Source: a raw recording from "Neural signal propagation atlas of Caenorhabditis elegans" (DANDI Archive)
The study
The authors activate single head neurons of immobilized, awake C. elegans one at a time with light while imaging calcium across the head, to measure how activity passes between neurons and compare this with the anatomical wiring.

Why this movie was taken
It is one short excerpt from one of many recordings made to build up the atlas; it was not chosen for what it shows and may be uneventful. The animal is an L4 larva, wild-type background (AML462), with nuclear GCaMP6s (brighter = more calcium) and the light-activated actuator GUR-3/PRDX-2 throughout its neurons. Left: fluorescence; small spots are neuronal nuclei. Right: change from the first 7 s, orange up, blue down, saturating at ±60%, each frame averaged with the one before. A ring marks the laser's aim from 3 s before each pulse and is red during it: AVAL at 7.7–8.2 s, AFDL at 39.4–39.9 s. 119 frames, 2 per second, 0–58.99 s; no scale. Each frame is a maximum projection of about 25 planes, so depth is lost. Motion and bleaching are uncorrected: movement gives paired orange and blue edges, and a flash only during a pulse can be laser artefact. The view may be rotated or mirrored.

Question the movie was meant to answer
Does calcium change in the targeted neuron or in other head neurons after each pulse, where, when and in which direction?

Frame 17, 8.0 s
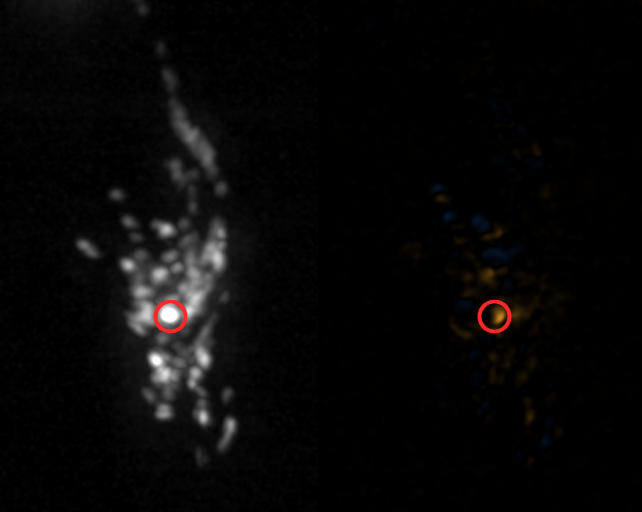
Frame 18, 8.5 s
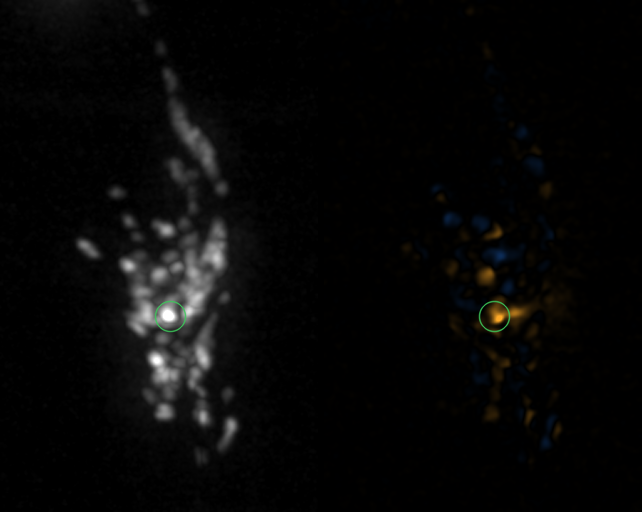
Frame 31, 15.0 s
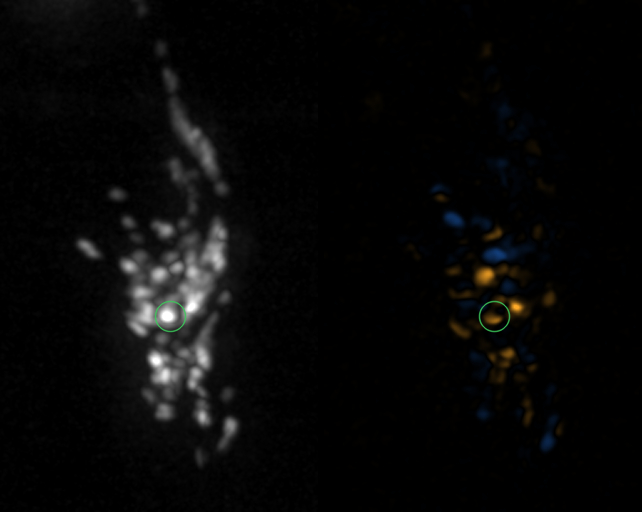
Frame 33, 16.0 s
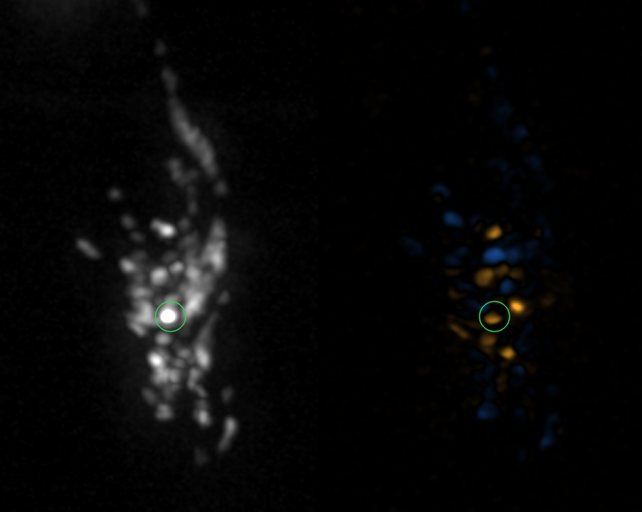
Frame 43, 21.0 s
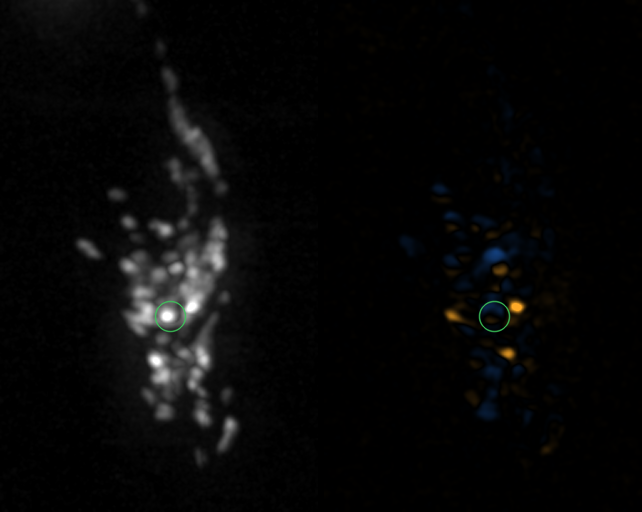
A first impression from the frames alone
Two-stage response beside AVAL: immediate step, then growth for seconds after the light is off. Seen: the patch steps up with the pulse and holds about 20-40% up. A compact spot within it then grows to about 60-70% by 15 s, holds to about 23 s and fades by about 32 s. The cluster beside AFDL behaves differently: it steps up, plateaus and decays without a second growth. Inference: a later peak is not expected from direct light alone, so recurrent excitation, peptide signalling, lingering actuator activity or a second cell with delayed input is possible. A chance spontaneous event in a second nucleus is the main rival.

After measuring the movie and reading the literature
Early glow and later rise: probably different sources
Beside the stimulated worm neuron a faint glow appears with the light pulse and a bright spot grows about five seconds later; in this one recording they are probably two overlapping sources in a flattened image rather than one cell responding in two stages, and whether the pulse caused the later rise is untested.

What the claim needs and could not be given: three-dimensional traces, neuron names, repeated AVAL pulses and an unstimulated control. Everything below rests on one AVAL pulse in one movie.

The reader proposed one nucleus beside AVAL that steps up with the light and then grows after it is off. The brightness changes are there. At the late spot fluorescence is about 18% up at 8.5-11.5 s, 82% up at 15-23 s and 26% up at 32-38 s, with a pre-pulse scatter of 3%; frames reach the display ceiling, so the peak is a lower bound.

A single two-stage cell is probably not the source. Outside the drawn ring, a site eight pixels nearer AVAL's lower edge falls from +33% to +8% while the late spot climbs from +15% to +82%. In held-out frames the early signal is better placed at its own position in 6 of 7 frames. I put two sources at about 0.75. Several measurements restrain this. My first early peak lay on the drawn ring; masking it leaves a separation of roughly 3-5 pixels, less than half a spot. The early signal is only 47 counts against 27 in a placebo window, a late-position source explains part of it, and a greedy two-source fit gained almost nothing. The late spot and its distant partner may both begin a slow ramp early.

That partner, a nucleus 48 pixels away, follows the late spot with a smoothed correlation of 0.94. Both flicker with depth sweeps, but flicker sensitivity does not predict slow change in other nuclei and the two are 7 deviations out. A calcium rise in two cells is likely; its amplitude is uncertain. The projection could easily have merged sources into one apparent two-stage response, and frame averaging and saturation in the right panel blur the steps.

Cause is open. In five other worms 21 of 32 large rises began 2-10 s after a pulse, twice expectation, but merging simultaneous rises leaves 10 of 20 against 6.2 (p=0.054). None stimulates AVAL. About half a rise like this would be expected by chance in the window, and the partner rises again at 41-52 s without the spot. Recruitment and spontaneous activity are about equally likely.

The AFDL patch lies elsewhere and does step and decay, though a nucleus at the AFDL aim grows later, so the reader's contrast is not a control.

The nearest opened paper, the source atlas, reports variable downstream responses and multi-hop signals and says most close neighbours are silent. What is left is an unidentified example. Peptides, recurrent excitation and lingering actuator activity are untested.

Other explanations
Source of the two stages: (a) one cell with direct plus delayed input, or a slow ramp, about 0.2. For: the late site itself is up early, the distant partner has a similar early value, separation is small. Against: checks above. Lingering actuator activity in one cell is included here and does not explain the distant partner. (b) Depth sampling, about 0.05. For: sweep flicker, spot r=-0.93 with the flicker mode. Against: flicker sensitivity does not predict slow change in other nuclei (r=0.10) and the two late nuclei are 7.1 and 7.2 residual SD out. 
Cause: (c) spontaneous co-active pair, about 0.45. For: 5 of 39 nuclei have detected rises, so about 0.5 expected among all nuclei at 3-8 s after the pulse, though simultaneous pairs make events non-independent; the partner also climbs at 41-52 s without the spot; cluster-level pulse timing in other worms is only p about 0.05. (d) Recruitment by AVAL, about 0.45. For: timing and suggestive clustering. Against: one pulse, no control. 
AVAL halo is disfavoured for the late spot: AVAL bright area anticorrelates frame by frame (-0.79), although AVAL is display-saturated. Laser flash alone does not explain a signal lasting to about 11.5 s.

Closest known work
Nearest opened: PMC10632145 (passages): same strain, method and kind of event, variable downstream responses to single-neuron pulses; differs by 3D identities, repeated trials and unstimulated nulls. What is left as new: only this unidentified single-trial example. PMC11228852, TWISP (opened, passages): actuator strain; GUR-3 transients have rise and fall times similar to odour-evoked ones; no two-stage neighbour response in passages read. PMC6624016 (search abstract only): stereotyped whole-brain activity loops; no targeted pulse in the abstract. PMC8139836 (search abstract only): neural activity outlasting stimuli through motor feedback; behaving animals.

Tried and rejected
Disfavoured: AVAL halo, laser flash, whole-head depth shift. Own earlier claims withdrawn or narrowed: 6-7 px separation (ring overlap); two sources at 0.88; pulse clustering p=0.0014 (weakens to about 0.05 when co-timed rises are merged). Greedy two-source fit: uninformative. AFDL patch: another place, so not a matched control.

